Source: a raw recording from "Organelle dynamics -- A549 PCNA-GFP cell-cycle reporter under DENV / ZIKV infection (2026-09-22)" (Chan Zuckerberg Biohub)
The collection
Live A549 human lung adenocarcinoma cells, endogenously tagged with PCNA-GFP, were left uninfected or infected with Dengue or Zika virus at MOI 5 (one well each, 28 fields per condition; 70,000 cells seeded per well) and imaged in 3D on the mantis correlative label-free and light-sheet microscope. This is one field of the uninfected control; it was not chosen for what it shows and may be uneventful. Fields of one well can overlap, so they are not independent replicates.
What is shown: left, fluorescence, white = PCNA, a reporter of DNA replication foci and so of S phase; right, label-free phase of the same field, one plane. 0.227 µm per pixel; 91 frames, 30 min apart, from 3 h to 48 h after the other wells were infected; no virus or drug is added to this well in the record. The fluorescence is a projection that may not span the cells' whole depth, reduced in size and shown at gamma 0.55 with fixed contrast; the brightest parts can saturate. Bleaching, drift and focus are not corrected. Virtual-stain channels and nuclear tracks are not shown.

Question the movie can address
How do PCNA signal and cell appearance behave over time in uninfected cells, as a reference for the infected wells?

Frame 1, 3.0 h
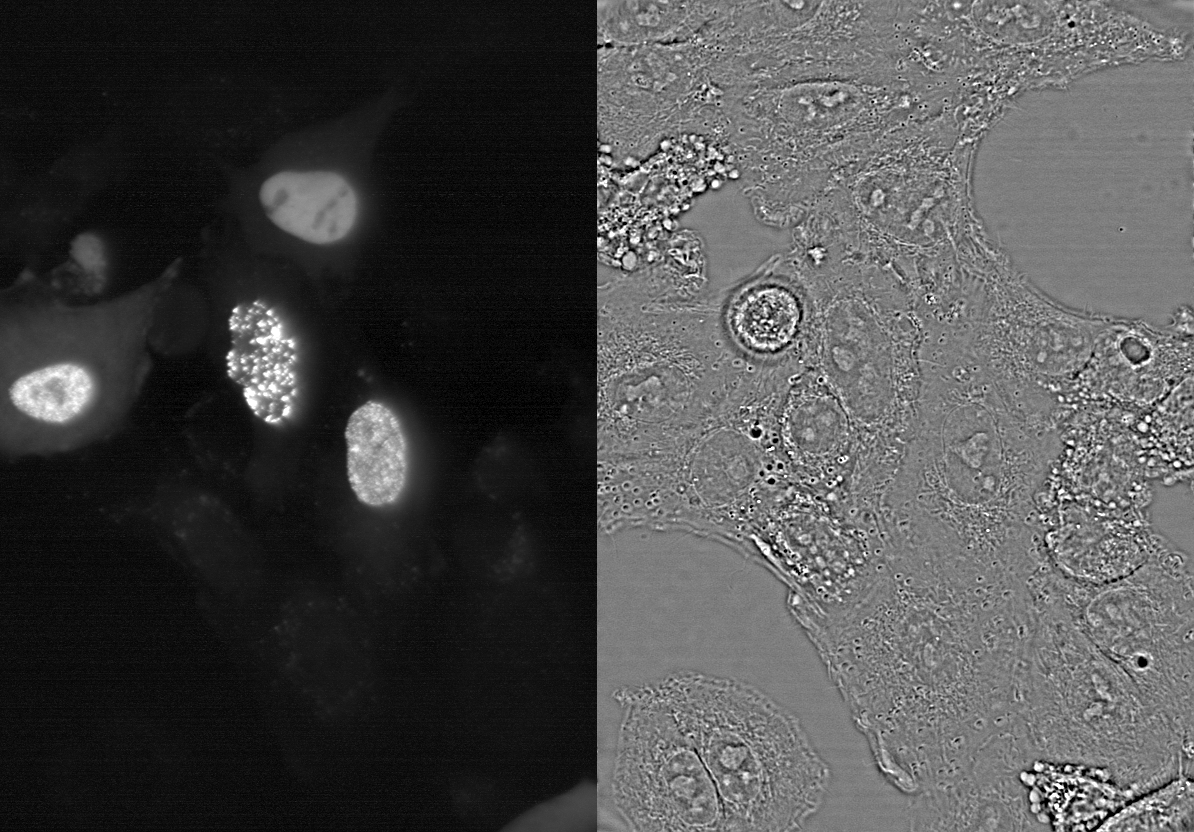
These are A549 lung adenocarcinoma cells, spread as a patchy epithelial sheet with open gaps and carrying GFP on their own PCNA. PCNA is the ring-shaped clamp that holds DNA polymerases on the template. It is diffuse in the nucleus in G1 and G2 and gathers at replication sites in S phase, so its pattern works as a cell-cycle clock. With no virus here, the movie can show how often cells replicate, divide and die on their own, the baseline for judging the Dengue and Zika wells.

The population is asynchronous. One nucleus holds smooth PCNA excluded from its nucleoli, so that cell is in G1 or G2, which a single frame cannot separate. Two nuclei are finely granular, as in early to mid S. The central nucleus has coarse, bright clusters, the pattern known from late S, when heterochromatin replicates.

Phase reveals many more nuclei than PCNA does. Because cycling cells need PCNA, the dark ones probably lack the tag or express it weakly, so only a minority can be staged. Some cells already look unhealthy, granular and blebbed, one with faint PCNA beside it. A rounded, nearly PCNA-negative cell could be mitotic or dying; later frames should decide.

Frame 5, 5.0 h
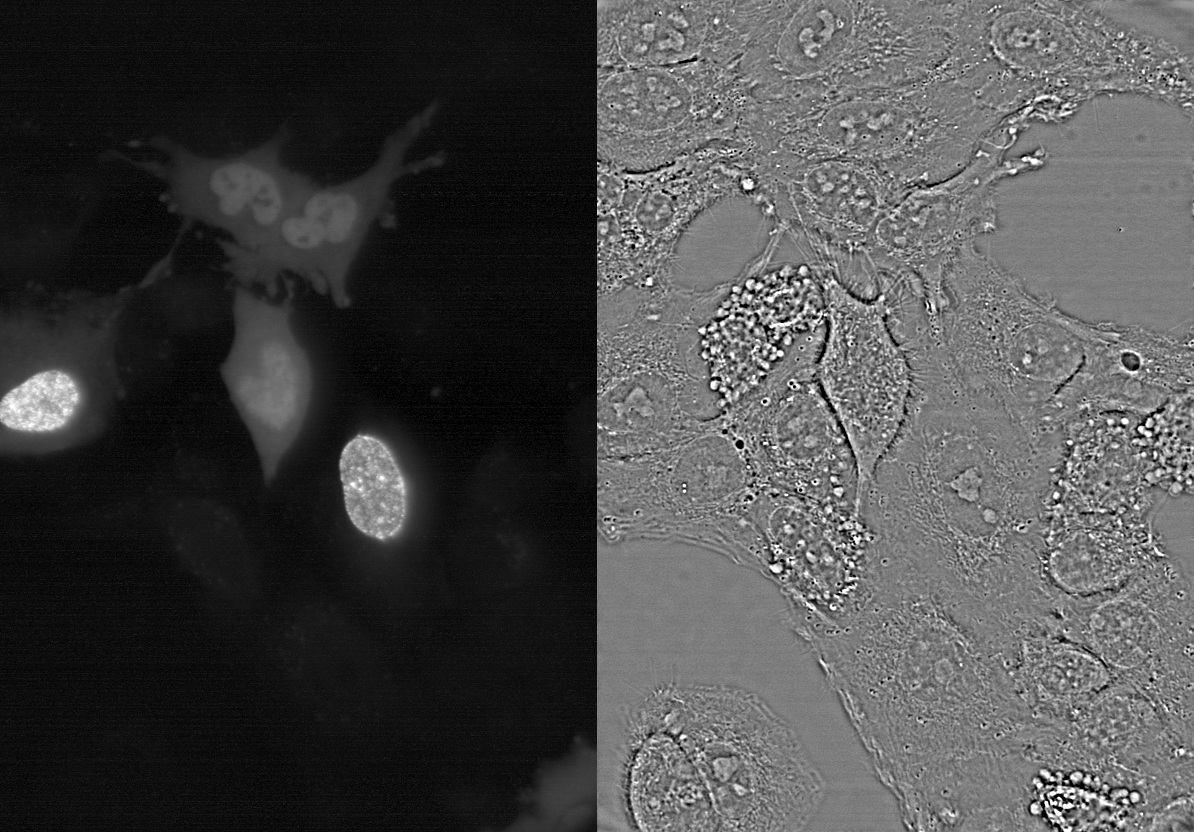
The cells are cycling fast, and the uppermost PCNA-positive cell proves to have been in G2. By 3.5 h its nuclear envelope had broken down, spreading PCNA through the cell, and by 4.0 h it had split in two. The daughters respread within an hour, weakly reimporting PCNA into lobed nuclei that are still re-forming in early G1.

The central cell finished replicating: its late-S clusters dwindled to a few foci by 3.5 h and were essentially gone by 4.0 h as clamps unloaded. By 5.0 h it has shrunk onto retraction fibres and PCNA has flooded the cytoplasm, so it is entering mitosis after a G2 of only about an hour. The two granular nuclei remain in S; the right-hand one now has coarser foci and a bright rim, consistent with mid S.

The rounded PCNA-negative cell was mitotic, since it divided. Correction: at least some blebbed cells I called unhealthy were probably respreading daughters, as the tagged daughters briefly blebbed the same way.

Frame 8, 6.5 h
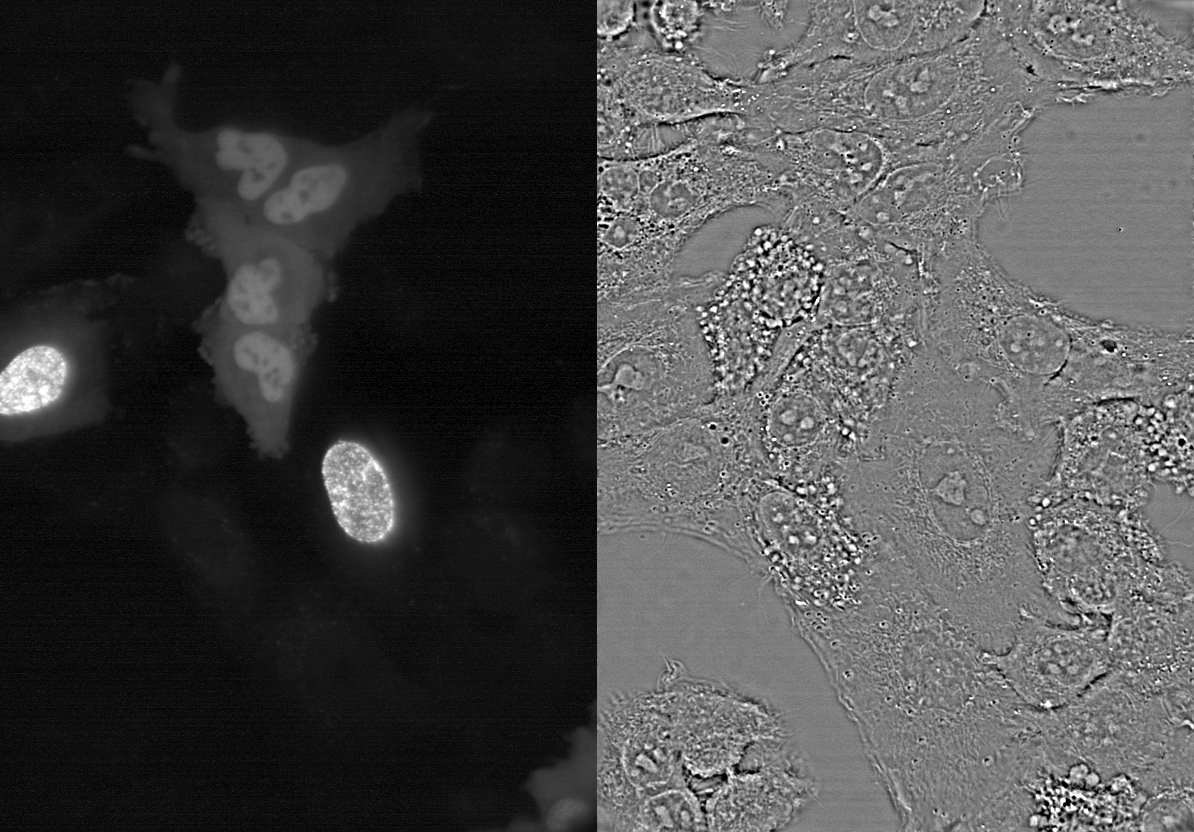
The central tagged cell completes mitosis, passing from nuclear-envelope breakdown to two rounded daughters within about half an hour. Both daughters hold diffuse PCNA at 5.5 h, flatten by 6.0 h, and by 6.5 h have concentrated PCNA in smooth nuclei with dark nucleoli, so envelopes and import have been restored. They carry no replication foci, as expected in early G1, when origins are probably being licensed but not fired.

The older sister pair also remains focus-free about 2.5 h after dividing. Its nuclei are still lobed, which suggests this shape can outlast envelope assembly, contrary to my earlier reading that lobing meant they were still re-forming.

The two S-phase nuclei keep their dense foci. The left one is becoming patchier, while the right one keeps a bright rim, so replication is continuing at changing sites.

PCNA-negative cells are dividing too: one at the right retracted at 5.5 h and split by 6.0 h, and another rounded and divided at the upper left.

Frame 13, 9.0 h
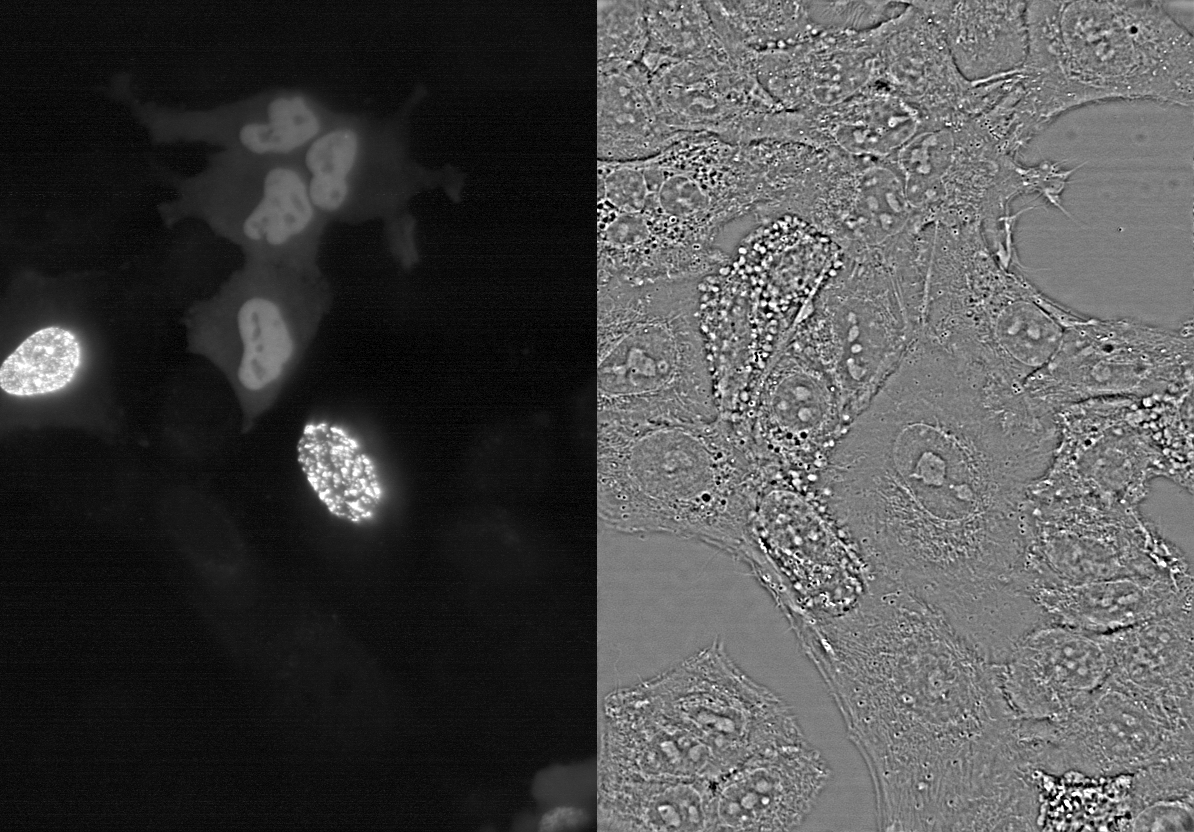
The right-hand S-phase cell passes from mid into late S. Its fine, rim-edged foci begin to coarsen at about 7.5 h, and by 9.0 h they are coarse, bright clusters separated by darker nucleoplasm. Clamps are probably now concentrated on late-replicating heterochromatin, while early domains have finished and unloaded theirs. This nucleus has carried foci since 3.0 h, so its S phase already exceeds 6 h. The left nucleus keeps dense, patchy foci, so not all S-phase cells reach this transition together.

All four tagged daughters remain without foci, about 3.5 h and 5 h after division, consistent with continuing G1. The younger pair's nuclei enlarge and the lower one brightens modestly, probably through continued import and growth. The younger sisters also migrate apart, one joining the older pair.

A PCNA-negative cell at the top retracts by 8.0 h, appears as two blebbing bodies at 8.5 h and has flattened by 9.0 h, consistent with another division. The central granular cells stay vesicle-rich, so those are not just respreading daughters.

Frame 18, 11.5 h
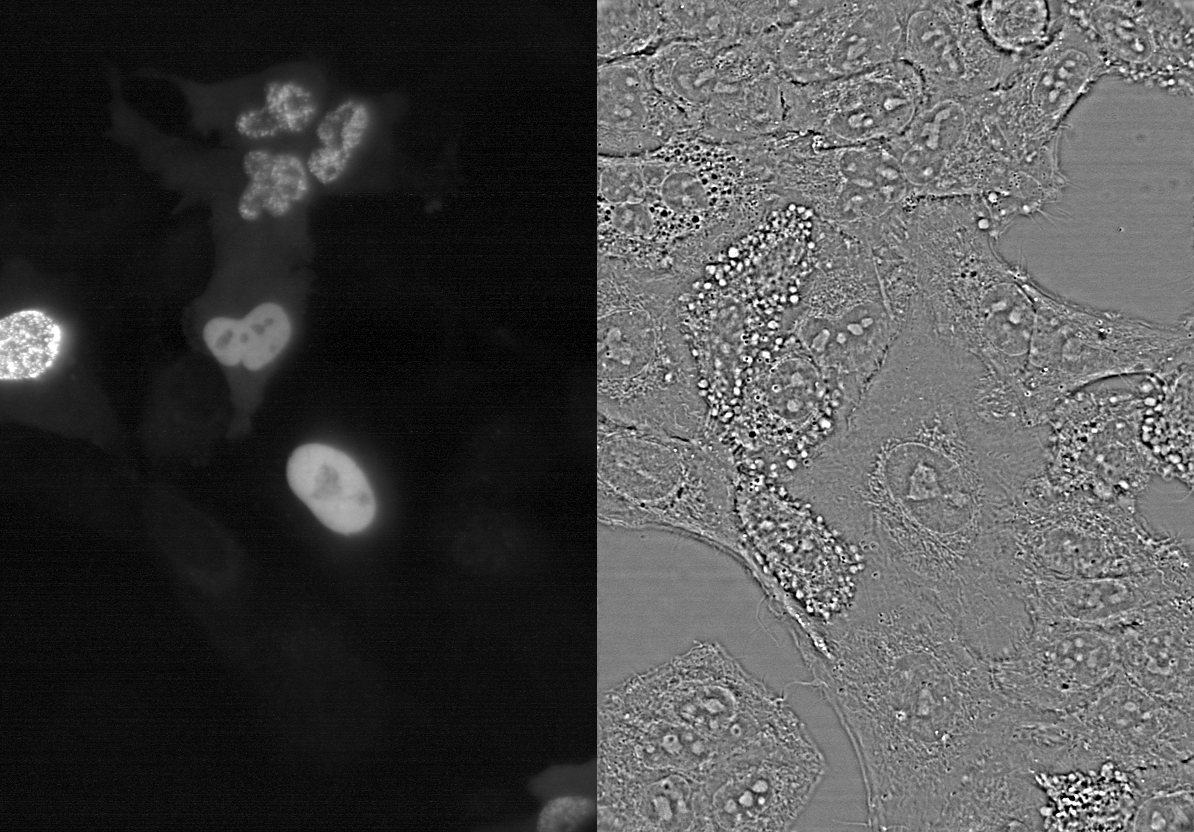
The right-hand cell finishes S phase, while three tagged daughters begin theirs. Its coarse late-S clusters persist at 9.5 h, but by 10.0 h PCNA is smooth through the nucleus except for a few residual specks, so most clamps have unloaded and joined the free nucleoplasmic pool. Having carried foci since at least 3.0 h, it spent over 6.5 h in S. It remains flat and interphase at 11.5 h, so its G2 has already outlasted the central cell's roughly one hour.

In the daughter cluster, origins fire and clamps load one nucleus at a time. The right nucleus, one of the older sisters, has foci by 10.0 h after a G1 of about 6 h. The middle one, the younger sister that migrated in, follows by 11.0 h after only about 5.5 h. The upper one, the other older sister, follows by 11.5 h after about 7.5 h. The lower daughter is still in G1. Their nuclei are still lobed, so lobing does not prevent S entry. The left nucleus stays in S, more than 8 h on.

A PCNA-negative cell at the upper right retracts at 9.5 h and divides by 10.0 h; another rounds up at the top by 11.0 h.

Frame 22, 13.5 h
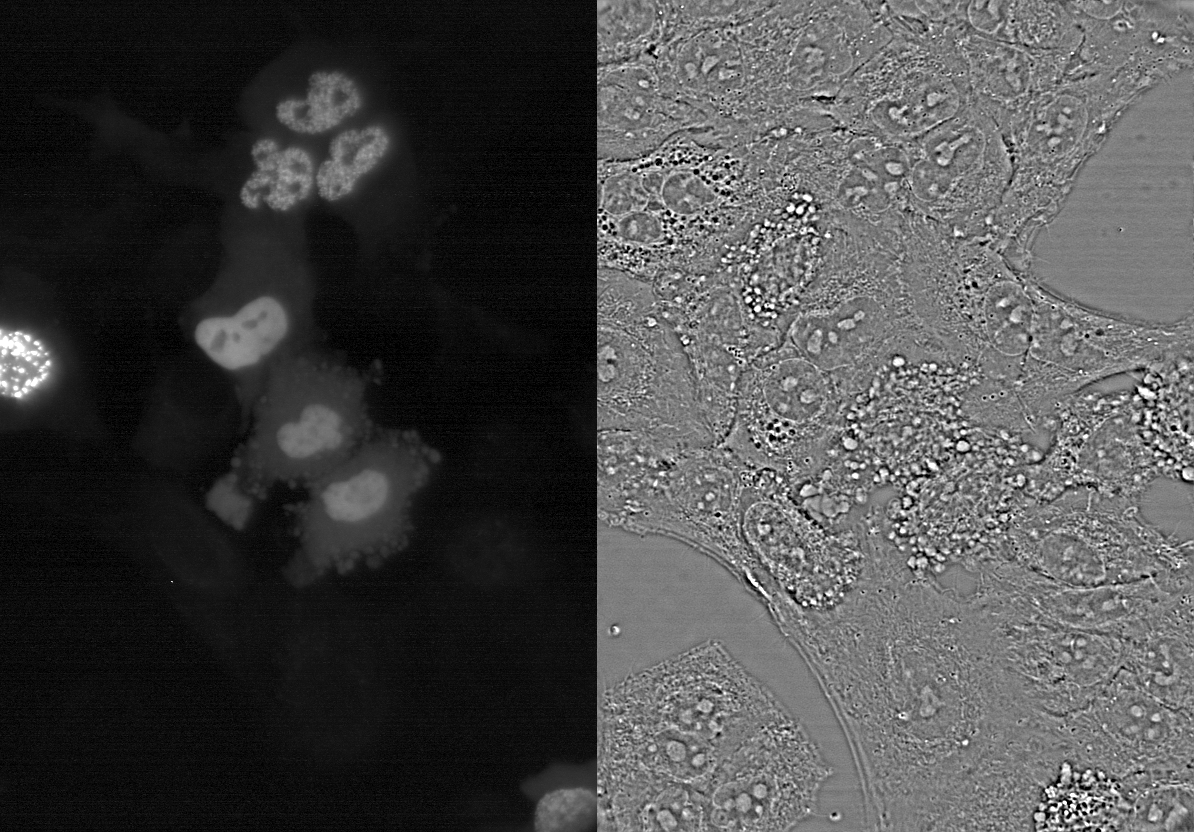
The right-hand tagged cell ends G2 and divides. Its nucleus is intact at 12.0 h, but by 12.5 h the cell has rounded onto retraction fibres and PCNA fills it evenly, diluted after nuclear-envelope breakdown; a faint darker band may be the chromosome plate. Two blebbing daughters appear at 13.0 h. By 13.5 h they are respreading and reimporting PCNA, although much remains cytoplasmic. Its G2 therefore lasted about 2–2.5 h, against about 1 h in the central cell.

The left nucleus moves from dense, patchy foci into discrete, bright clusters, most clearly from 13.0 h. This is the late-S pattern, more than 10 h after it was first seen replicating.

Three older daughters continue replicating. The lower one is still smooth about 8 h after birth, while its sister had foci by 11.5 h, so sisters can differ in G1 length by at least 2 h.

A PCNA-negative cell at the left gap edge rounds at 12.0 h, then blebs and respreads, consistent with another division.

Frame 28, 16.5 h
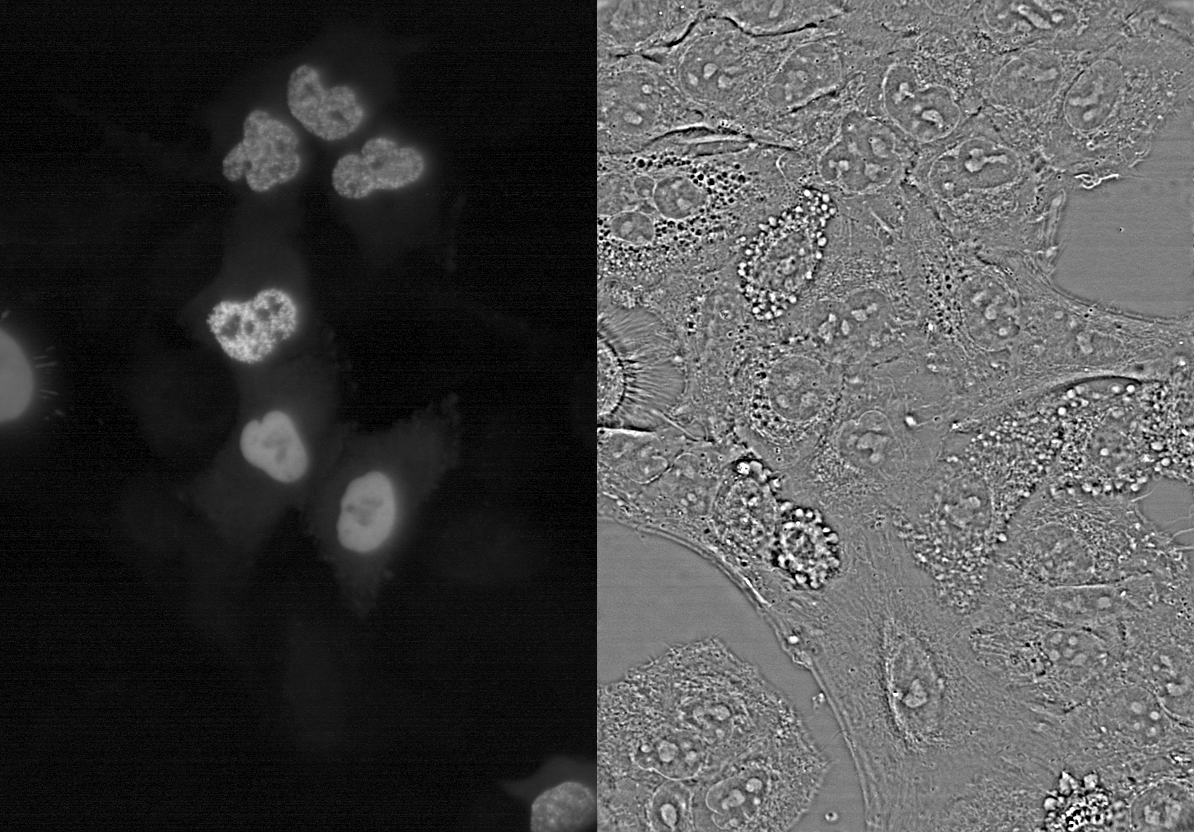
The left tagged cell completes its cycle. Its late-S clusters dwindle to a few specks by 14.0 h and vanish by 14.5 h as clamps unload. By 16.5 h it is rounded onto retraction fibres with dimmer, even PCNA, so it is probably entering mitosis after envelope breakdown. Its S phase thus exceeded 10.5 h and its G2 lasted about 2–2.5 h, like the right-hand cell's.

The lower daughter, smooth at 15.0 h, carries foci throughout its nucleus by 15.5 h, so many origins probably fired within half an hour. Its G1 lasted about 10 h, roughly 4 h longer than its sister's. The three older daughters remain finely granular in S. The newest pair has finished respreading and cleared PCNA from cytoplasm into smooth G1 nuclei.

A vesicle-rich PCNA-negative cell at the left gap edge rounds at 15.0 h and divides by 16.0 h. It lay flat beside the cell that rounded at 12.0 h, so these are two neighbours dividing about 4 h apart. Because it was packed with vesicles right up to rounding, vesicles alone do not mark a dying cell here.

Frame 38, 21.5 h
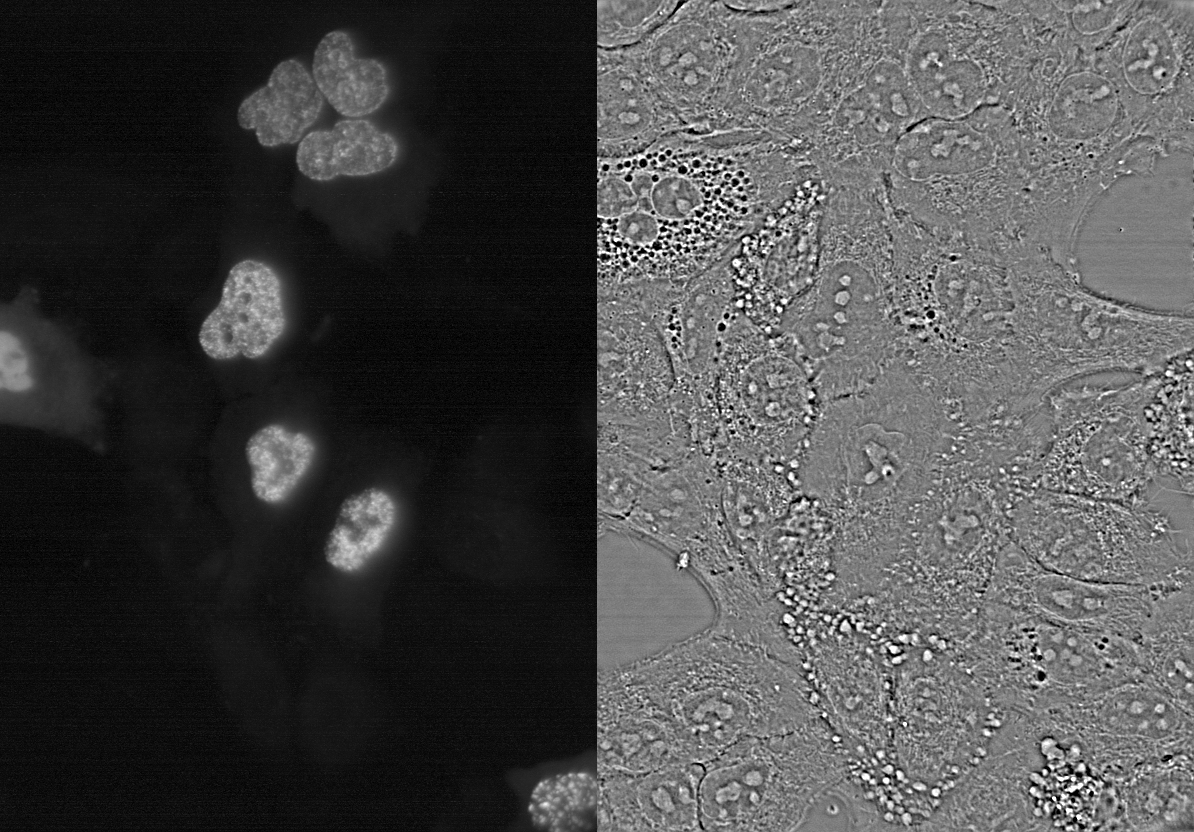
The newest sister pair leaves G1 almost in step. Both nuclei are smooth at 19.0 h; the lower one loads clamps by 19.5 h and the upper by 20.0 h, as origins fire. Their G1 lasted about 6.5–7 h, so sisters need not diverge as the earlier pair did.

The left-edge cell has exited mitosis. By 17.0 h a respreading, blebbed cell already has PCNA back in a nucleus; its sister is probably out of view. Considerable PCNA is still cytoplasmic at 21.5 h, so although the nucleus re-formed promptly, reimport looks slower than in earlier daughters.

The three older daughters remain in S after roughly 10–11.5 h, with some brighter foci emerging. The later-starting daughter keeps dense foci in an enlarging nucleus, while the lower-right nucleus develops coarse clusters, consistent with later S.

An elongated cell beside the left gap rounds at 20.5 h and becomes two blebbing daughters by 21.0 h. Its faint fluorescence while rounded suggests weak tag expression, though autofluorescence is possible. Neighbours are spreading into that gap.

